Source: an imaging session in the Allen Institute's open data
# A still picture flickers in visual cortex: sustained ensembles and a 4 Hz rhythm

A mouse sits motionless in front of motionless stripes. In its primary visual cortex, one or two hundred of the recorded neurons take up that particular pattern and stay active for as long as it is shown. Yet they are not steady. Every few seconds they drop together to about half strength, and for a second or so the surrounding tissue beats four times a second. Then the beat stops and the same cells return. The screen has not changed and the mouse has not taken a step.

This alternation filled much of one imaging session in one mouse. It was strongest in the deepest cells, nearly absent in front of a blank screen, and cut short by movement or by a new picture. It dimmed the cortical image of the stripes without erasing it.

## The circuit and the experiment

Primary visual cortex receives the eye's signals through the thalamus, mainly in layer 4, which passes them up to layers 2 and 3. Many of its neurons prefer edges of one orientation, and some also care exactly where the light and dark bars fall. Most experiments probe them with brief or moving stimuli. An early training stage of the Allen Institute's change-detection task does something rarer: it leaves one picture standing for many seconds.

A six-month-old male mouse, head-fixed on a wheel, viewed a static grating that switched between vertical and horizontal 324 times in an hour. A grating typically stayed for 9 seconds, and once for 59. Licking just after a switch earned water, and licking too early postponed the switch. Each orientation came in two versions, rotated by 180 degrees from each other. I call these twins A and B, and take them to differ in where their stripes fall. Five minutes of grey screen came before and after the task, and a repeated short film ended the session.

The calcium indicator jGCaMP8s was expressed in excitatory and inhibitory neurons alike and concentrated in their cell bodies. The microscope followed 3,848 neurons in eight stacked planes, each 400 µm across, from 44 to 322 µm deep. That probably spans layer 1 to about layer 4.

The mouse worked for 19 minutes. It answered 53 of 63 changes, not counting those with free water, typically in half a second. Its habit of licking every four seconds or so would have caught only 31% by luck. Then it quit, and answered 4 of the remaining 234. It fidgeted but hardly ran.

## One neuron in seven holds the picture

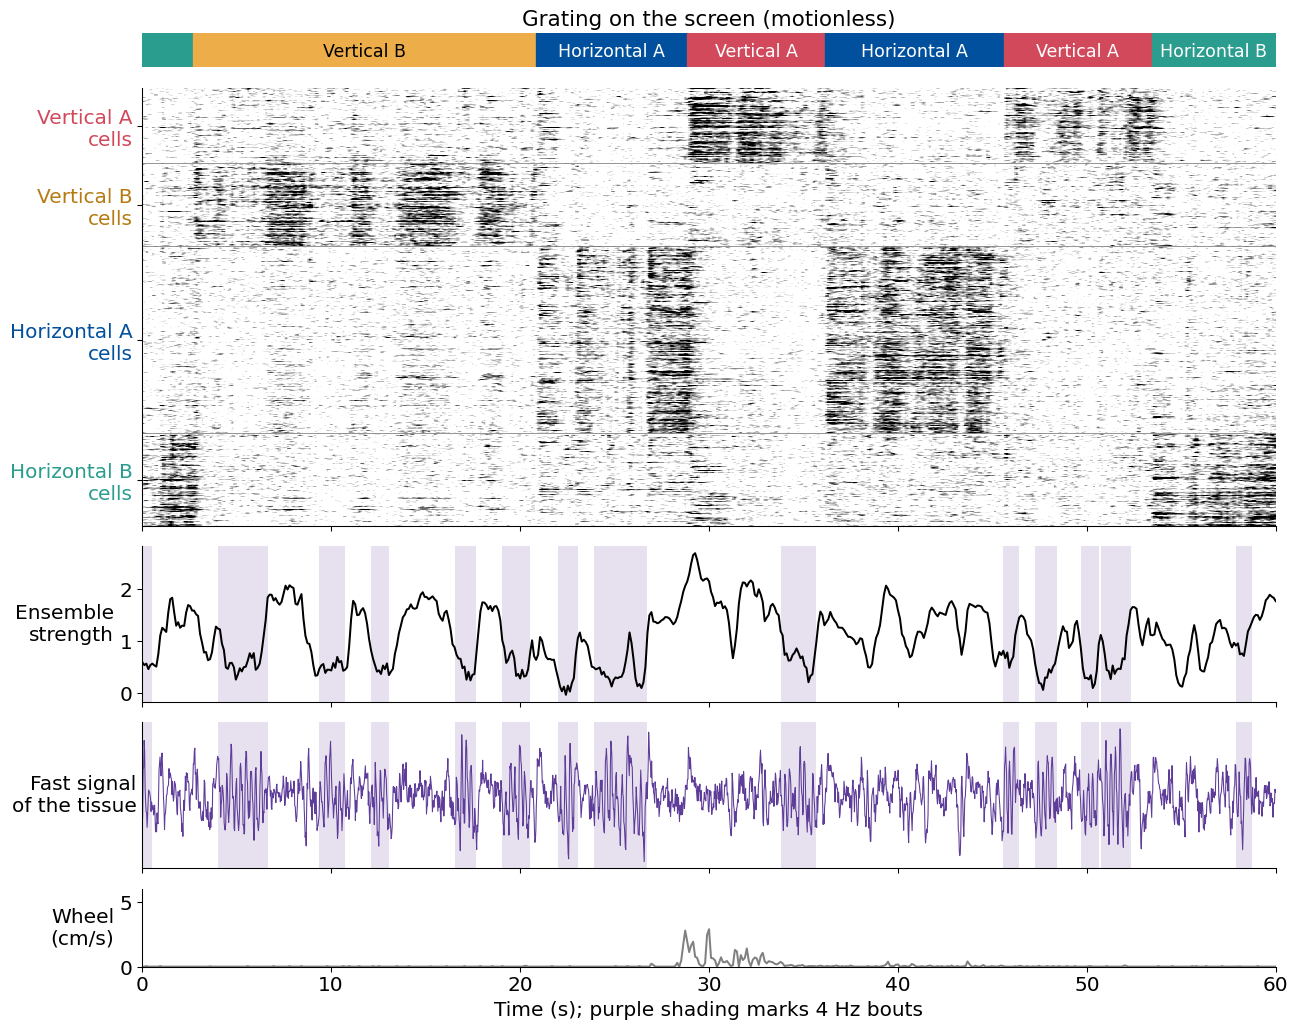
The figure shows a minute of activity from the period after the mouse had quit. Each row is a neuron, darker when active, grouped by the grating it prefers. Each grating turns on its own block of cells, and each block is cut by pale vertical gaps.

A change of grating first set off a broad, short response. It excited 64% of all neurons, or about 40% once the glow of the surrounding tissue is fully discounted. It peaked at about 0.2 seconds and was gone from the population average in little more than a second. A more selective pattern remained. Several seconds later, 80% of neurons still distinguished the gratings at least slightly, and 527 (14%) were strongly and persistently driven by one of them. I call these four groups ensembles. They had 91, 100, 111 and 225 members, the largest belonging to horizontal A.

The ensembles evidently signalled stripe position as well as orientation. A typical member gave the twin of its preferred grating only 19% of its full response. Members made up 27% of neurons in the two deepest planes and 6% at 86 to 163 µm. Among cells with similar signal quality the contrast was smaller but remained, at 20% against 8%.

Below, ensemble strength means the activity of the ensemble whose grating is on screen. Its average is 1, and its level under the other orientation is 0. It faded slowly if at all. In the longest gratings, mostly shown while the mouse worked, it was still 0.83 beyond 20 seconds and 0.70 beyond 30, although only eight lasted that long. After the mouse quit, it did not fade over a grating's first 20 seconds. Half a second of population activity identified which of the four gratings was showing 96% of the time, in presentations not used to build the readout. Beyond 20 seconds it was practically always right.

The likely source is sustained thalamic input to cells with separate light and dark regions in their receptive fields. That would explain both the sensitivity to stripe position and the concentration at depth.

## The ensembles sag together in bouts of a 4 Hz rhythm

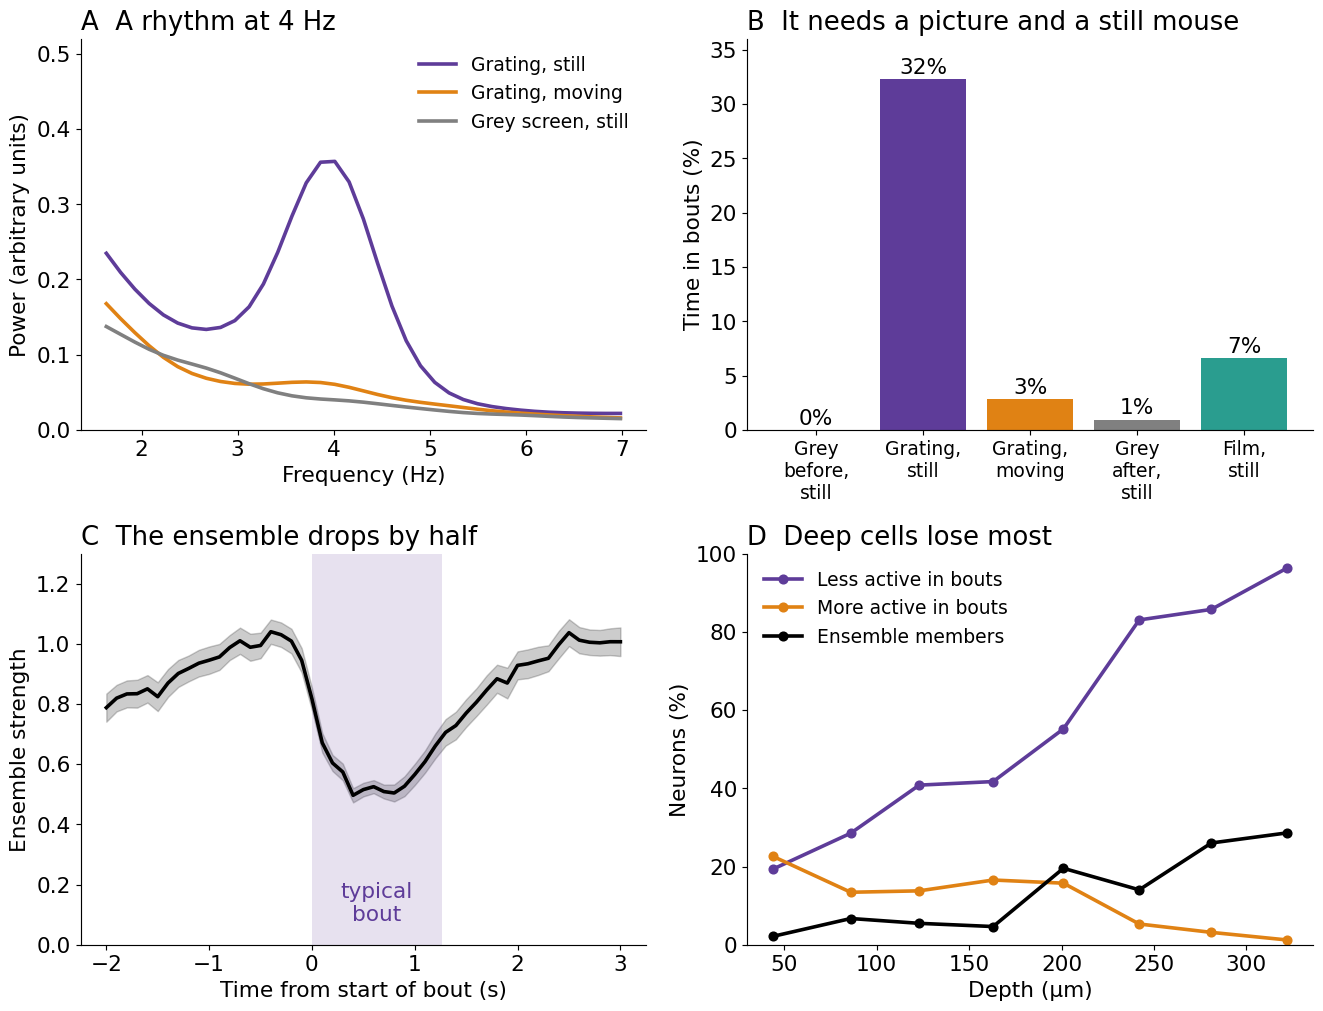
The gaps in the first figure are collective. While the mouse was still, two random halves of an ensemble rose and fell together with a correlation of 0.92. The whole ensemble swung 3.5 times as widely as it would have if its members had fluctuated independently.

During most of these gaps, the fluorescence of the tissue between the cell bodies oscillated (panel A). The task hour held 493 bouts of this rhythm, with a median length of 1.3 seconds and a maximum of 5. Their frequency hardly varied: nine in ten lay between 3.6 and 4.3 Hz. Bouts took up 32% of the time that the still mouse faced a standing grating, or 27 to 40% under stricter and looser definitions.

In the still mouse, ensemble strength was 1.15 between bouts and 0.50 within them (panel C). It was lower during bouts in 176 of the 177 presentations that contained both states, so slow drift cannot explain the difference.

Depth mattered greatly (panel D). Bouts lowered activity in 91% of neurons in the two deepest planes, but in only 37% at 86 to 163 µm. In those upper planes 15% of cells became more active, against 2% at depth. The gradient survived matching cells for signal quality (91% against 50%) and stronger removal of background fluorescence. Deep ensemble members kept about a third of their response during a bout, and upper ones about two thirds. The deepest cells, presumably nearest the thalamic input, were thus both the likeliest to hold the picture and the most suppressed.

Breathing or brain motion could also shake an image at 4 Hz, but they fit poorly. Four cells in five brightened in step even after their shared background was removed, whereas displacement should brighten some and dim others. In 92% of ensemble members the beat was larger when their own grating was showing, typically by a factor of 1.7. The beat also all but vanished when the equally still mouse faced a grey screen.

Electrical recordings have found a similar rhythm in mouse visual cortex. Einstein and colleagues (2017, Journal of Neuroscience) described visually evoked 3–5 Hz oscillations of membrane potential that reduce responsiveness. Nestvogel and McCormick (2022, Neuron) tied the rhythm to the loop between thalamus and cortex and likened it to the alpha rhythm, though its origin is still debated. The bouts here are probably the same event. If the thalamus switches from steady firing to bursts separated by silences, its cortical targets should both pulse and lose average drive. That matches the depth profile, but the thalamus was not recorded.

## The rhythm needed something to look at

An idling rhythm might be expected to thrive on a blank screen. This one did the opposite (panel B). In the still mouse, bouts occupied none of the grey period before the task, 1% of the grey period after it, and 7% of the film. They filled 34% of still time in the last two minutes of gratings, and none in the first two minutes of the grey that followed. Gradual drowsiness would hardly produce so sharp a step. Other studies do see spontaneous bouts, however, and calcium could miss a rhythm too weak to make cells fire.

The particular picture mattered too. Bouts took 18% of still time under horizontal A and 38 to 39% under each of the other three gratings. The difference held both early and late in the hour. Bouts were also commonest 2 to 4 seconds after a change (43% of the time) and rarer beyond 10 seconds (18%).

The ensembles themselves were nearly quiet on grey. In 446 seconds of stillness, none ever reached its average strength under its own grating. Only a faint kinship remained: members of one ensemble, in different planes, had a spontaneous correlation of 0.019, against 0.013 for members of different ensembles. The excess was well beyond chance and equally large before and after the task. It did not extend to cells that preferred twin gratings, which suggests shared inputs or connections that respect stripe position.

My guess is that steady visual drive loads the inhibitory feedback of the thalamocortical loop until it begins to ring. The relation cannot be simply more drive, more rhythm, because the grating with the largest ensemble produced the fewest bouts. Familiar stimuli are known to promote oscillations near 5 Hz (Gao, Lim and Chubykin, 2021, Journal of Neuroscience), but one session cannot show whether experience contributed here.

## A bout dims the picture but does not blind the cortex

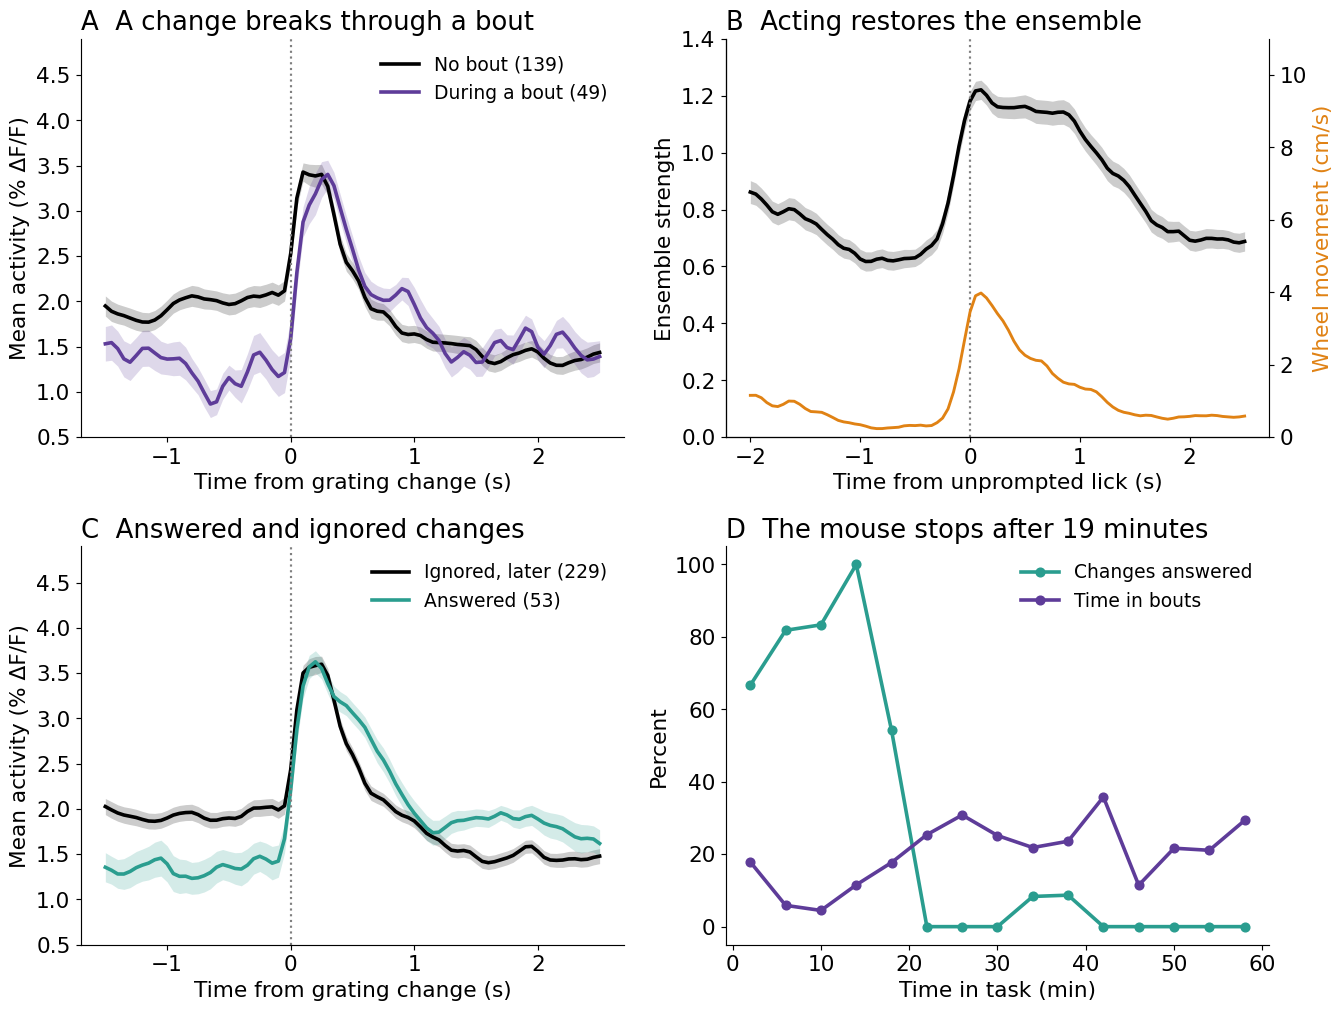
It is tempting to read each bout as a moment of not seeing. The neurons argue against that. The grating could be identified from their activity 95.5% of the time within bouts and 96.2% between them. With thousands of cells contributing, half the signal was ample. A small group did feel the loss: 50 random neurons identified the grating 62% of the time within bouts and 82% between them.

New events also got through (panel A). In the resting mouse, 49 changes arrived while the rhythm was running and 139 while it was not. The incoming ensemble reached a strength of 0.98 in the first case and 1.02 in the second. The population response started lower and peaked slightly later during a bout, but rose just as high. The change also tended to end the bout. The rhythm carried on through the next second in 12% of cases, against 32% when nothing changed. Earlier, while the mouse was still working, it earned water on 9 of the 10 changes that fell in a bout.

These intact responses make closed eyelids an unlikely cause of the gaps. They also put a limit on the reduced responsiveness reported elsewhere. Here the rhythm weakened the response to what was already present and spared the response to a large change. A strong volley from the retina probably overrides the oscillation. A faint change might fare worse, and none was tested.

## Movement refreshes the picture, and may sometimes swap it

While it was working, the mouse often licked with no change to prompt it, usually with a brief push on the wheel. Across 175 such occasions, ensemble strength nearly doubled, from 0.62 to 1.18, and it rose on 90% of them (panel B). The rise was half complete 0.15 seconds before the tongue touched the spout, at about the time the wheel began to turn. It subsided within two seconds.

The starting level was low because, in the working mouse, the ensembles were weak between movements even outside bouts: 0.66, against 1.15 after it quit. That level climbed gradually over the first half hour, so either time or engagement could be responsible.

The boost favoured the picture on the screen. Its ensemble gained nearly three times as much as the ensembles for the other orientation. Movement also suppressed the rhythm, which took up only 3% of moving time. Ending bouts was not the whole effect, since strength rose from 0.71 to 1.12 even when no bout had preceded the lick.

There was little sign of a false sighting beforehand. Three quarters of a second before a lick, the other orientation's ensembles were no more active than at comparable moments with no lick coming, and the current ensemble was 0.14 weaker. The late rise more probably belongs to the act itself, through arousal signals that raise the gain of thalamus and cortex, or through small eye movements that refresh the retinal image.

There is indirect evidence that the eyes did move. Ten times, in the middle of an unchanging grating, activity jumped clearly from one ensemble to its twin. All ten jumps came in restless spells, with movements too frequent to tie a jump to any one of them. Nine occurred on vertical stripes. Likewise, the population identified horizontal gratings almost without error but confused the vertical twins 8% of the time, and the boost at a lick was larger on vertical stripes (0.77 against 0.41). Head-fixed mice shift their gaze mostly sideways, during attempted head movements (Meyer, O'Keefe and Poort, 2020, Current Biology). Such a shift moves vertical stripes across receptive fields and leaves horizontal ones in place. Eye position was not available, so this remains an inference.

## The cortex kept reporting changes after the mouse quit

When the mouse stopped working, bouts became commoner (panel D), rising from 15% to 29% of the time between movements. Longer stillness is enough to explain this. In the resting mouse the rhythm rebuilt slowly after each movement, filling 6% of the first three seconds, 20% of the next seven and 32% thereafter. The working mouse almost never paused for ten seconds, and in pauses of equal length it had at least as many bouts.

The first response to a change reached the same level as before (panel C). Mean fluorescence peaked 3.6% above resting level for the 53 answered changes, and also 3.6% for 229 later, ignored ones. The part specific to the new grating was, if anything, larger for ignored changes. The early response identified the new grating about 93% of the time in both cases.

Two things did differ. Activity just before a change was lower in the working mouse (1.4% against 2.0%), so the step up was larger. Activity also stayed high for longer, during the time when the mouse was moving and drinking. Neither need reflect attention, because the working period came first and had longer gratings and more movement.

The information needed for the task was therefore present in this cortex all hour. The failure to act probably arose downstream, in motivation. The mouse even left several free drops of water untouched for minutes.

## Each grating leaves a negative that lasts at least ten seconds

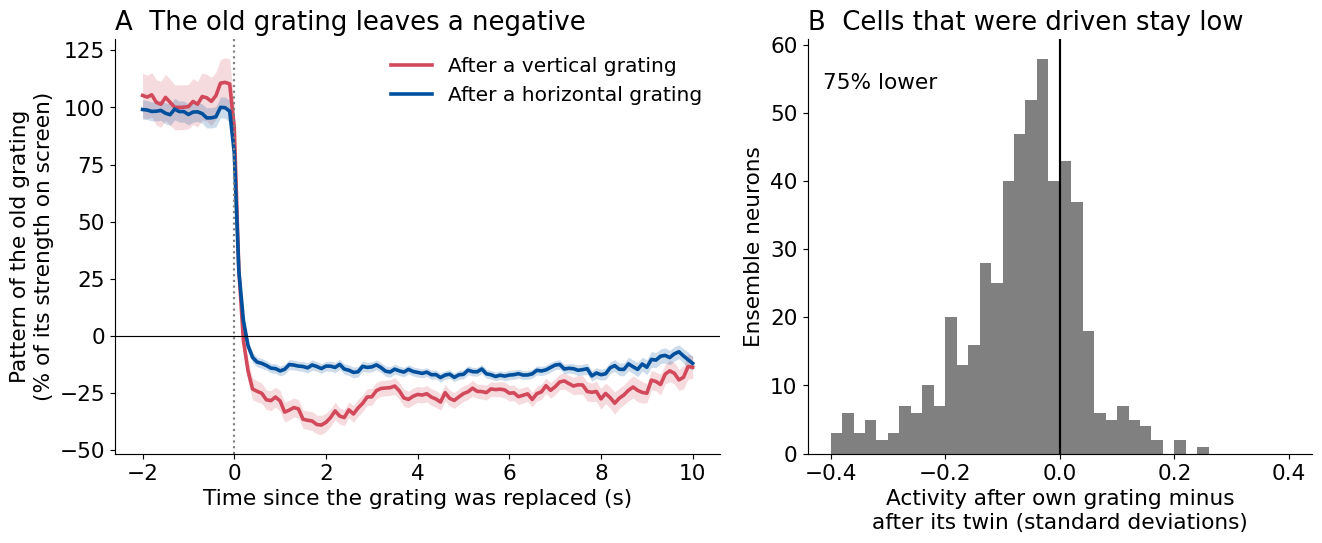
When a grating was replaced, the pattern of activity that distinguished it from its twin did more than disappear. Within half a second it reversed sign, so that the population leaned towards the departed grating's twin (panel A). Over the next six seconds this negative had 15% of the original strength after horizontal gratings and 28% after vertical ones. At 8 to 10 seconds it still had 11% and 23%. All this time a grating of the other orientation filled the screen.

The effect was small in each cell but widespread. Three quarters of ensemble members were less active after their own grating than after its twin (panel B). Together the neurons revealed which twin had gone before in nearly 80% of presentations. Longer viewing tended to deepen the negative, though the trend was weak. It was about the same whether or not the mouse was working. The grating still to come had no such effect, as expected of a true aftereffect.

The trace could alter the next response. A horizontal grating that returned after one vertical interlude evoked an onset pattern at 0.92 of its usual strength, against 1.10 when the previous horizontal grating had been its twin. The noisier vertical responses showed no reliable difference.

Adaptation specific to a pattern is well known in mouse visual cortex (LeDue and colleagues, 2013, Frontiers in Neural Circuits). This trace is specific to one twin, reversed in sign and slow to fade, like a negative afterimage. It could come from local light adaptation in the retina or from lasting hyperpolarisation of the driven cortical cells. A slow undershoot of the calcium signal may contribute, though it would less easily explain the altered onset response.

## What this session adds

In this one mouse, the cortical response to an unchanging scene had a stable membership and an unstable strength. The stripes, and probably the direction of gaze, set which cells were active. The 4 Hz rhythm and the animal's movements each changed how active they were by about a factor of two, within a second. An average over trials would show a modest plateau, a blend of two distinct states. Whether the stripes fade for the mouse during a bout is unknown, but its cortex stayed ready for the next change.

